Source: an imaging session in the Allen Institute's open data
# In a still mouse, visual cortex fires again after the picture has gone

A picture flashes for a quarter of a second and the screen returns to grey. In this mouse, the primary visual cortex responded and then fell quiet. A third of a second after the picture had vanished, it became active again. This rebound involved more than half of the recorded neurons, and for a third of all cells it was the highest point of the flash cycle. It was prominent only while the animal sat still. It might be taken for inattention, but it was as large while the mouse worked as after it stopped trying.

The same column of cortex also showed a sharp division by depth. Its fastest cells, and most of the cells that announce a picture's disappearance, lay in one thin sheet.

## The circuit and the experiment

Primary visual cortex receives the eye's signals through the thalamus, mainly in layer 4. Layer 4 drives layers 2 and 3 above it, and layer 5 below sends output to the rest of the brain. Layer 1, at the surface, holds a few inhibitory cells. Deep layers also project back to the thalamus, closing a loop that can oscillate.

One six-month-old female mouse expressed the calcium indicator jGCaMP8s in neurons of all types, tethered to ribosomes to concentrate it in cell bodies. Two-photon imaging followed 3,390 neurons in eight planes, at nominal depths of 44 to 312 µm, 10.7 times a second. Most were presumably excitatory, but none was identified by type. Activity is given as ΔF/F, the percentage change in a cell's fluorescence. Timings finer than one frame come from averaging many flashes.

The mouse was in training, at the stage that introduces natural images. For an hour, one of eight images flashed for 250 ms every 750 ms, and licking when the image changed earned water. Five minutes of grey screen came before and after, and a film ended the session.

Performance was patchy. Leaving aside 19 changes that came with free water, the mouse caught 68 of 282 (24%), with a median delay of 0.48 s, and licked at 4.8% of comparable repeats. It caught 30 of 48 changes in one good stretch, but only 5 of 101 in the last twenty minutes. It mostly sat still or fidgeted on its wheel, and did most of its running late in the session.

## 1. Each flash ends in a pause and a rebound

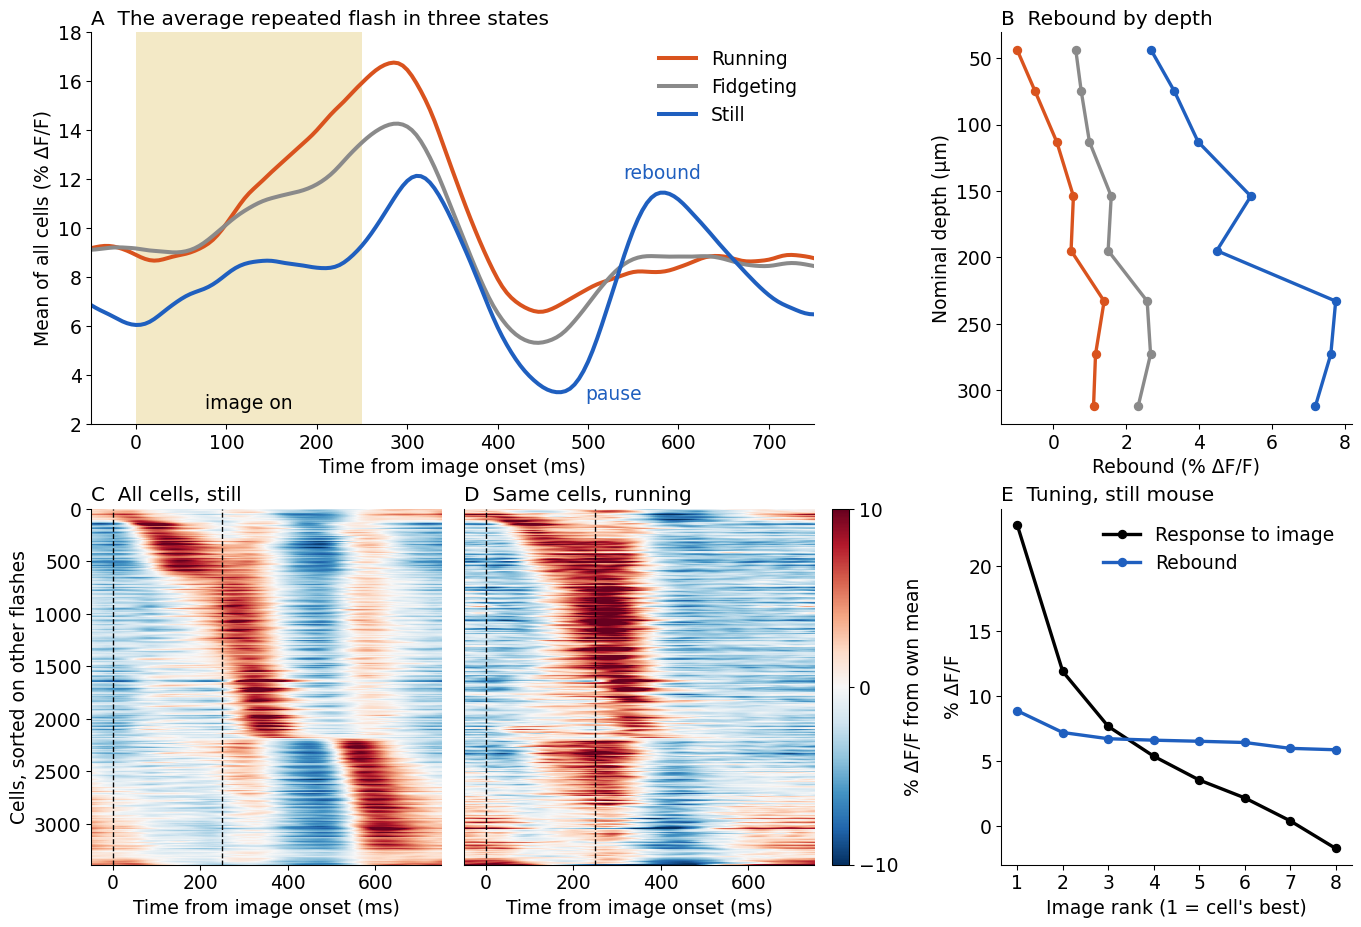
In the still mouse, mean activity stood at 6.0% when a repeated image appeared and averaged 8.5% during its presentation (panel A). It peaked at 12.1% just after the image ended. It then fell to 3.3%, well below its starting level, about 220 ms after the offset. At about 330 ms after the offset it climbed back to 11.5%, although nothing had happened on the screen. The offset set the timing: flashes that ran 17 ms short or long shifted the rebound accordingly.

The size of this rebound is its height above the mean of the pause and the end of the grey gap. Measured flash by flash, which blunts the peak a little, it was 5.6% ΔF/F. It was reliable in 56% of cells and reversed in only 0.3%. For 34% of cells it was the highest point of the average cycle (panel C). All eight images produced it, and it was as large after a new image as after ten or more repeats. Glow from surrounding tissue does not explain it, since 49% of cells kept it when that background was subtracted in full.

The rebound was strongest in the deep planes, at 7–8% from 233 µm down against about 3% in the top two (panel B). It reached half height first at 195 and 312 µm, and about 25 ms later near the surface. It also needed a stimulus. On a steady grey screen, the still cortex had less than a tenth as much fluctuation at 3–5 Hz as it had during the flashes.

The two peaks were 270 ms apart, which would be one cycle of a rhythm near 3.7 Hz. Other work describes visually evoked oscillations at 3–5 Hz in mouse visual cortex (Einstein and colleagues, 2017) and ties this band to the thalamus (Nestvogel and McCormick, 2022). A likely mechanism is that the volley at the offset recruits inhibition, in the loop with the thalamus or within the cortex, and cells fire together when the inhibition ends. The thalamus was not recorded here, and the next flash always arrived before a longer rhythm could show itself.

## 2. The rebound fades as movement begins

The rebound shrank from 5.6% in stillness to 1.7% during fidgeting, at wheel speeds of around 4 cm/s, and to 0.6% during running. The response to the image went the other way, rising from 2.3% in stillness to 3.8% during running. Activity thus gathered around the picture itself (panel D). A shallower pause survived running, so the overshoot depends most on stillness.

The switch was quick, and it began before the wheel turned. Rebounds falling 0.3–0.6 s before a start were full size, at 5.8%, but those in the last 0.3 s had already shrunk to 2.5%. In the first 0.3 s of movement they measured 1.0%, because activity stayed high throughout the gap. The first flash after the mouse stopped already produced 4.5%, and the figure crept up to 6.6% after twelve seconds or more of rest.

Slow drift cannot account for this. Rebounds in stillness stayed between 5.4% and 5.9% for the first fifty minutes and fell to 3.5% only in the last nine, when the mouse ran often. They exceeded those during fidgeting in every period. Interest in the task mattered little: still rebounds measured 5.5% in periods of frequent licking and 5.2% in minutes without a lick.

A likely explanation is that the arousal accompanying movement depolarises thalamic and cortical cells, so that they no longer burst on release from inhibition. Pupil size was not available, so movement and arousal cannot be separated. The dependence on movement also seems steeper than in some earlier recordings, where similar oscillations remained strong in moving mice (reviewed by Gao and colleagues, 2021).

## 3. The rebound is mostly not a replay of the image

The task requires the mouse to remember a picture across half a second of grey. A second wave in that gap could refresh the memory by reactivating the cells that had just responded. For the most part it did not.

In all, 41% of cells were driven by at least one image, meaning a reliable rise of more than 10% ΔF/F. In the still mouse these cells gave 23% to their best image and −2% to their worst, with the images ranked on separate flashes. Their rebounds after those same images were 8.9% and 5.9% (panel E). Among cells that no image drove, 48% rebounded anyway.

Each cell had its own dependable rebound size, which correlated at 0.94 between halves of the data. That size was almost unrelated to the cell's average image response, with a correlation of 0.05.

Some image information did remain. The pattern of a single rebound identified the preceding picture 55% of the time, against 12.5% by chance, although lingering calcium from the image response may contribute. The rebound looks mainly like a shared pulse, which each cell follows according to its own excitability or wiring.

## 4. One thin sheet reports onsets and offsets first

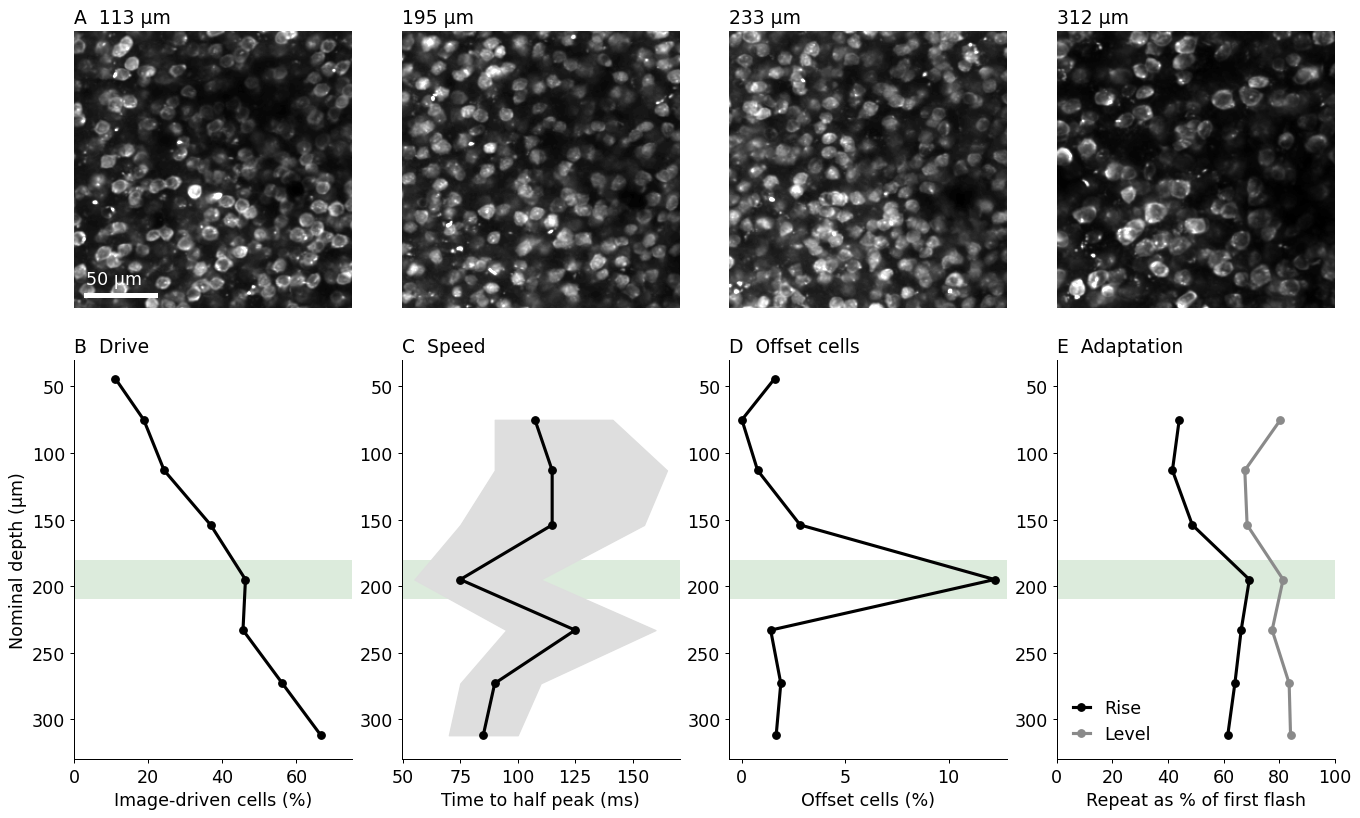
The share of image-driven cells grew with depth, from 11% in the top plane and 19% at 75 µm to 67% at 312 µm (panel B). The others were not necessarily blind, since 61% of them responded repeatably to the film.

Speed followed a zigzag (panel C, showing the median and the middle half of cells). Cells at 195 µm, the green band, reached half their peak in a median of 75 ms, and 37% of them did so within about 60 ms. Cells one plane above took 115 ms. Cells one plane below, only 38 µm deeper, were the slowest of all at 125 ms. The two deepest planes were fast again, at 90 and 85 ms. The zigzag held in stillness, during fidgeting, and among cells with similar response sizes. The planes at 154 and 195 µm were scanned at the same instant, so their 40 ms difference does not come from the order of scanning.

The fast sheet also held 73 of the column's 114 offset cells, which respond sharply when pictures disappear. Counted in the moving mouse, they made up 12% of that plane and under 3% of every other (panel D). They reached half height about 45 ms after the offset and, unlike the rebound, stayed strong during running. Picked by the same rule, offset and onset cells were about equally selective.

The sheet's speed suggests direct input from the thalamus. Anatomy helps only in part (panel A). Cell bodies at 195 µm were small and crowded, about 10.4 µm across, but so were those from 113 to 233 µm. The two deepest planes stood apart, with sparser cells about 12.4 µm across. My guess is that the fast sheet is layer 4, the slow plane lies at the top of layer 5, and the large fast cells are deeper layer 5. In rat touch cortex, deep layer 5 is known to receive its own thalamic input (Constantinople and Bruno, 2013). Against this reading, 195 µm is unusually shallow for layer 4. The nominal depths would have to be too small or this cortex thin, and no layer marker was available to decide.

## 5. Upper cells adapt more than deeper ones

Repetition weakened responses, as is usual in this task, and most of the loss came with the second flash. By the fifth to tenth flash of a preferred image, cells at 75–113 µm rose by only 43% as much as on the first. Cells in the fast sheet kept 69%, and those in the three planes below it nearly as much, about 60–65% (panel E, black). Offset cells responded about equally after new and repeated images.

Part of this gradient may reflect calcium left over from the previous flash, which was greater in upper cells. Judged by the level reached instead of the rise, the contrast with the fast sheet narrowed to 73% against 81%, and it vanished at 75 µm (grey). Estimated firing kept the contrast, at about 35% against 63%. Weak adaptation was shared by fast and slow deep cells, while the upper layers seem to put more weight on what is new. Synaptic depression could do this, and has been proposed as the memory that solves the task (Hu and colleagues, 2021).

## 6. Suppressed cells and a few extreme specialists

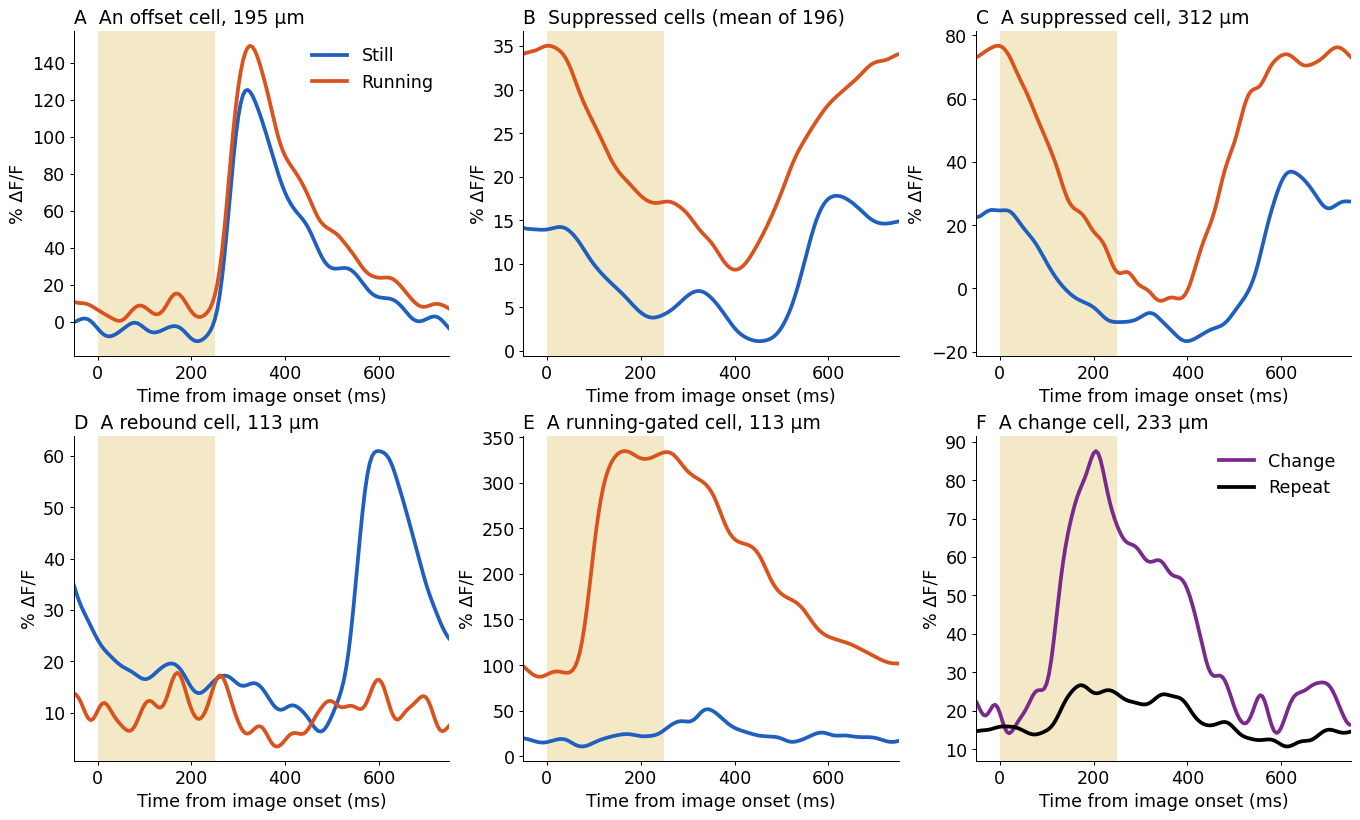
A group of 196 cells, 5.8% of the population, worked in reverse. They were active on grey and suppressed by pictures, typically by all eight (panels B and C). This was more than the fading of the previous rebound. The cells were picked out during movement, when rebounds are weak, and 99% of them also dipped during stillness.

Their suppression outlasted the picture, bottoming out 150–200 ms after it ended. Running raised their activity between pictures from about 15% to 35%, and a third of them tracked running speed, against 15% of other cells, though picking them during movement favours such cells. Inhibitory VIP cells are known to combine excitation by running with suppression by strong stimuli (Millman and colleagues, 2020), and some of these may be VIP cells. But they made up 4–11% of every plane, including the deepest, so others are probably excitatory cells under broad inhibition.

Four individual cells, chosen as extremes, show how specialised a neuron can be.

The strongest offset cell barely responded while a picture was present, then jumped by about 110% ΔF/F when it ended (panel A). It did so after all eight images and gave a clear response on 88% of flashes.

A cell at 113 µm rebounded by 48% in stillness and 3% during running (panel D). Unlike the population it was selective, with rebounds from almost nothing to about 90% depending on the image. Its largest rebound followed a picture that it had not visibly answered. When the mouse moved, it responded directly to a different picture.

Another cell at that depth responded fully only to one particular image together with running (panel E). It reached 287% with both, 23% with the image alone and 3% when the mouse ran in front of a grey screen. It was strongly active in all eight episodes in which the two coincided for more than one flash. A high firing threshold could produce this, as could a shift of gaze during running.

A cell at 233 µm rose by 39% for changes and 6% for repeats, and responded well to seven of the eight images when they were new (panel F). It responded on missed changes too, so it was not reporting the lick. Such cells were rare: only 22 gave at least 10% ΔF/F extra for seven or more of the images.

## 7. The cortex stirs before the wheel does

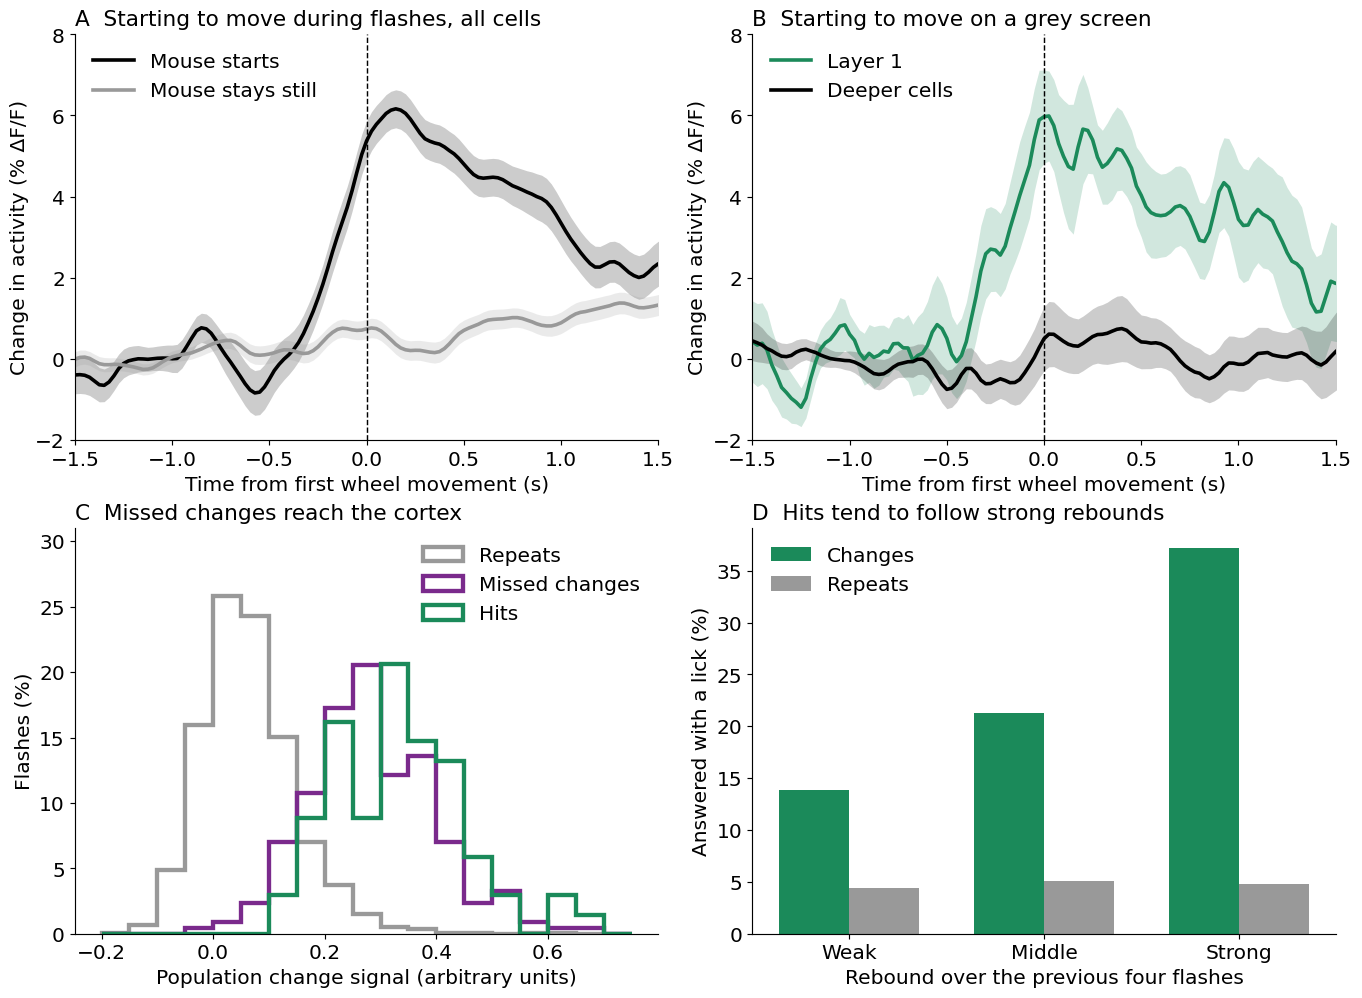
On 97 occasions during the flashes, the mouse began to move after two seconds of rest, without licking. Population activity started rising about 0.3 s before the wheel had shifted half a millimetre, and was near its peak by the time it did (panel A). Between 0.3 and 0.1 s before movement it was already 2.4% above the usual flash response. None of 100 matched sets of motionless moments gave more than 1.2%. The early rise was reliable in 6% of individual cells, and in about twice that share in the top plane and the two deepest.

A pure motor command should also appear without pictures, and in most of the column it did not. Before 18 starts on the grey screen, the population as a whole showed no rise. Only the 63 cells of the top plane, presumably layer 1, did so, by 3.2% (panel B). The tissue around them stayed flat.

With so few starts, and one plane singled out of eight, this is tentative. It suggests that an arousal signal reaches layer 1 ahead of movement, and that deeper cells reveal it mainly by handling visual input differently. The mouse may also have moved its face or shifted its posture before the wheel registered anything.

## 8. Missed changes reach the cortex, and hits tend to follow stillness

The mouse missed three changes in four, but the information was in its cortex. Population activity identified the image on virtually every hit and miss. A weighted sum of cells, tested on flashes not used to build it, also separated changes from repeats (panel C). At a threshold crossed by 5% of repeats, it flagged 85% of the changes the mouse caught and 72% of those it missed.

The change signal was at most slightly stronger on hits (correlation about 0.1). It did not explain the mouse's preferences either. The animal caught 18 of 34 changes to one image and 2 of 33 to another, and the cortical signal was no larger for the favoured one. Most failures in this session probably arose downstream, in motivation or in linking the signal to a lick.

Oscillations at 3–5 Hz are reported to reduce cortical responsiveness, so strong rebounds might be expected to precede misses. The reverse happened (panel D). The mouse caught 14% of changes after the weakest third of rebounds, 21% after the middle third and 37% after the strongest. Licking at repeats stayed near 5% throughout.

This does not show that rebounds help. The mouse caught 30% of changes after stillness and 18% after movement, and weak rebounds clustered late, when it had largely given up. Among changes met while still, the link vanished once other behaviour was allowed for. The safer conclusion is that a rebounding cortex was fully compatible with detecting a change.

## What remains open

These results come from one session in one animal. The cells' resting brightness rose by about 40% over the first forty minutes, for an unknown reason, so slow changes in amplitude deserve caution. Image preferences nevertheless held from early to late, with a median correlation of 0.87.

The main open question is whether the rebound is learned. Familiar stimuli are known to evoke stronger oscillations near 5 Hz (Gao and colleagues, 2021). Here the rebound was near full size within five minutes of the task starting, so it probably either predates training or was acquired on earlier days. Showing the same cells unfamiliar pictures, with longer gaps between them, would help to tell which.

